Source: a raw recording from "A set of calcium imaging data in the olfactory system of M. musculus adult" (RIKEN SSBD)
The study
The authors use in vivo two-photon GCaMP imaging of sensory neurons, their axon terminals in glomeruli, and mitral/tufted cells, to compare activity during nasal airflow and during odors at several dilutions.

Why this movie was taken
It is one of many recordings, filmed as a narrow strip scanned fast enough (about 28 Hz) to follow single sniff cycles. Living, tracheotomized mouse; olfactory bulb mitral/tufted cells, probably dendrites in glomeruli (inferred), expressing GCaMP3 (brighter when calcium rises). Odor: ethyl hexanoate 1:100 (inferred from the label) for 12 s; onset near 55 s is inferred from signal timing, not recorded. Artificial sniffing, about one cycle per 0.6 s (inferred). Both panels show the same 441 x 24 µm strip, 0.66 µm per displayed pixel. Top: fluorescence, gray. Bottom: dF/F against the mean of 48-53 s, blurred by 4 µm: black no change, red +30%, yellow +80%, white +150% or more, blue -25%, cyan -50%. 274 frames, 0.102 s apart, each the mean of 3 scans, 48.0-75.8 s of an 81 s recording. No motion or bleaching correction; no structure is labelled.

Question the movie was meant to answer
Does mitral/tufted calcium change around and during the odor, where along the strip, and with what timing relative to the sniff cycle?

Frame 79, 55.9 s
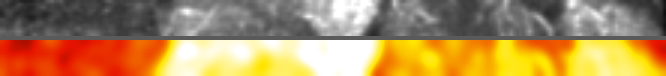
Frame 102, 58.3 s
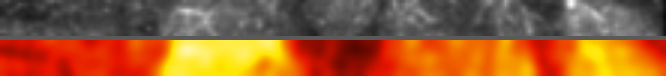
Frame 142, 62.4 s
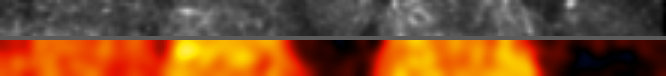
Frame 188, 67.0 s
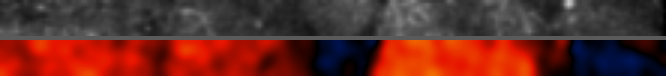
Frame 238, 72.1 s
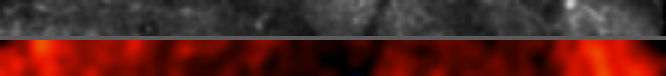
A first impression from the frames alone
Two zones that pulse together before the odor pulse in near-antiphase during it, and again after the silent period. Seen and measured in the notes: before the odor the zones peak within about 0.07 s of each other in a 0.60 s cycle. From about 57.8 s the zone beyond the spot falls while the far end peaks, and the opposition returns with recovery (71.9-72.1 s, and again near 75.5 s). A fixed input latency or a shared focus shift cannot give both states. Inference: each odor pulse may act as a net inhibitory or blocking pulse here, so calcium peaks when odor is lowest in the cycle. That would join the antiphase rhythm, the silencing and the post-odor return in one mechanism.

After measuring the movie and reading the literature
Odor flips the sniff rhythm in some glomeruli
In one strip of a mouse's smell centre, patches that pulse together with each artificial sniff of plain air change step: one beats opposite to a reference patch during a long odor, and after the odor four of five beat roughly opposite to it, the same way in four repeat recordings.

The tests that would decide the cause cannot be run here: a changed sniff rate, an odor measurement in the nose, receptor-terminal imaging in the same protocol, GABA block. The source paper was not opened. The timing below is measured; the cause is inferred.

Artificial sniffing makes olfactory bulb zones flicker every 0.600 s. Before odor, five glomerulus-like zones are nearly in step; the zone beyond the bright spot (D) leads the far end (L) by about 0.08 cycle.

The reader's observation holds in 4 of 4 trials. D opposes L in 0 of 44 cycles before odor, 16 of 16 at 57.4-60 s, and 36 of 36 after recovery. Lags are 0.49-0.53 and 0.39-0.43 cycle.

The reader missed a second part. After odor, A, B and C oppose L as well, in 33, 33 and 31 of 36 cycles. A and C kept step with L through the odor and were never silent. On a fixed clock, L returns to within 0.05 cycle of its pre-odor phase, while A-D end 0.35-0.62 cycle from theirs, in every trial. The four do not share one exact phase; they run from about 0.41 to 0.55 cycle after L.

Averaging, projection and excerpting are unlikely causes. All zones are compared in the same frames, the baseline is in step under the same processing, detrending order changes post-odor lags by at most 0.02 cycle, and injected in-step rhythms come back in step. Sharp zone borders argue against motion, which no independent channel could exclude.

The reader was right that one fixed latency does not explain D: its first odor rise is prompt. One blocking mechanism for opposition, silencing and return fits poorly, because B is silenced without clear opposition and A and C oppose without silencing. Net-suppressive inhalation in at least one epoch is my best guess (about 0.5). Late excitation is almost as likely (0.4): A, C and D never dip below their resting range after odor, B does so marginally in one trial, zone lags differ, and L's cycle amplitudes do not clearly predict the others.

The nearest paper I opened, PMC6597857, already reports inhalation-linked suppression of M/T cells by odor and by clean air, and PMC8059884 attributes inhalation-linked drops in glutamate to clean air. Odor-shifted phase is probably the central claim of Iwata et al. 2017, by title and memory. What may be new is the lasting post-odor change of step in four zones beside one that returns. It is one field, one odor and one dilution: repeatable, not shown to be general.

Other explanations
1. Late excitation: the same inhalation drives these zones about 0.25-0.33 s later (lower effective concentration, slow sorption, or mitral instead of tufted drive). For: lags differ between zones and from 0.5; signals stay above rest. Against: D's prompt first odor rise and A's step change soon after odor end. At one sniff rate, phase cannot separate delay from inversion. About 0.4; different epochs may have different causes.
2. Lateral inhibition paced by L. For: L alone keeps step. Against: B, between strongly swinging zones, shows no negative rhythm during odor, and cycle-by-cycle amplitudes of L do not clearly couple to A-D after odor (r 0.21, -0.30, 0.18, -0.24; n=36 each), a weak test. About 0.1; a sub-case of the net-suppressive reading.
3. Depolarization block per odor pulse in receptor neurons (the reader's inference). For: D opposes as its strong response collapses. Against: A and C flip when odor is removed, B silences without it. About 0.1 as the sole cause; also a sub-case.
4. Movement, focus, crosstalk, clipping, aliasing, projection or detrending. Against: zone-bounded sign, 4/4 repeats, in-step baseline under the same processing, injection control. Under 0.03. No registered or calcium-insensitive channel was available to close it.
5. Pump timing change. Cannot alter relative phase of zones in the same frames, and L keeps its clock phase.

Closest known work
Nearest opened: PMC6597857 (Short and Wachowiak 2019; passages read). Same: two-photon calcium imaging of M/T cells with artificial inhalation; inhalation-linked suppression by odor (9% of MC-odor, 2% of sTC-odor responses) and by clean air alone (21/231 sTCs, 2/89 MCs). Different: in the passages read, no structure goes from in-step to opposed and stays so after odor.

PMC8059884 (passages read): inhalation occasionally lowers glutamate, 'likely because of the inhalation of clean air'; suppression mostly inherited from input. Fits a peripheral clean-air reading; no in-step to opposed change in the passages read.

PMC7378796 (passages read): inhalation-linked hyperpolarization in putative tufted cells.

PMC4672005 (passages read): MTC latency and amplitude compared across concentration and adaptation; relevant to the late-excitation rival.

PMC5517565, PMC7335155, PMC8474650, PMC3610170, PMC13116878 (passages read): input-output, antagonism, adaptation, brain state, basal airflow activity; none of the passages describes this.

Not opened: Iwata et al. 2017 (no PMC id found), the most likely place for prior description.

Left as possibly new: the post-odor change of step in A-D while L returns to its own phase.

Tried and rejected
- Motion, focus, crosstalk, clipping, repeated frames as causes; detrending, and L rather than A-D moving.
- Three-scan averaging: a 0.1 s boxcar delays all zones alike, and zones are compared in the same frames, so it cannot create relative opposition; nor can row averaging or the fixed contrast. dF/F was recomputed from the gray panel, not from the colored one.
- A fixed odor-input latency for D.
- Waveform asymmetry to separate delay from inversion: uninformative.
- The flip as unique to D: rejected.
- One identical post-odor phase in A-D, claimed in my first draft: withdrawn, they differ by 0.14 cycle in every trial.
- L-paced inhibition by cycle amplitude: no clear coupling.
- First registration script failed; the replacement is confounded by brightness.
- Ten searches; source paper not found.

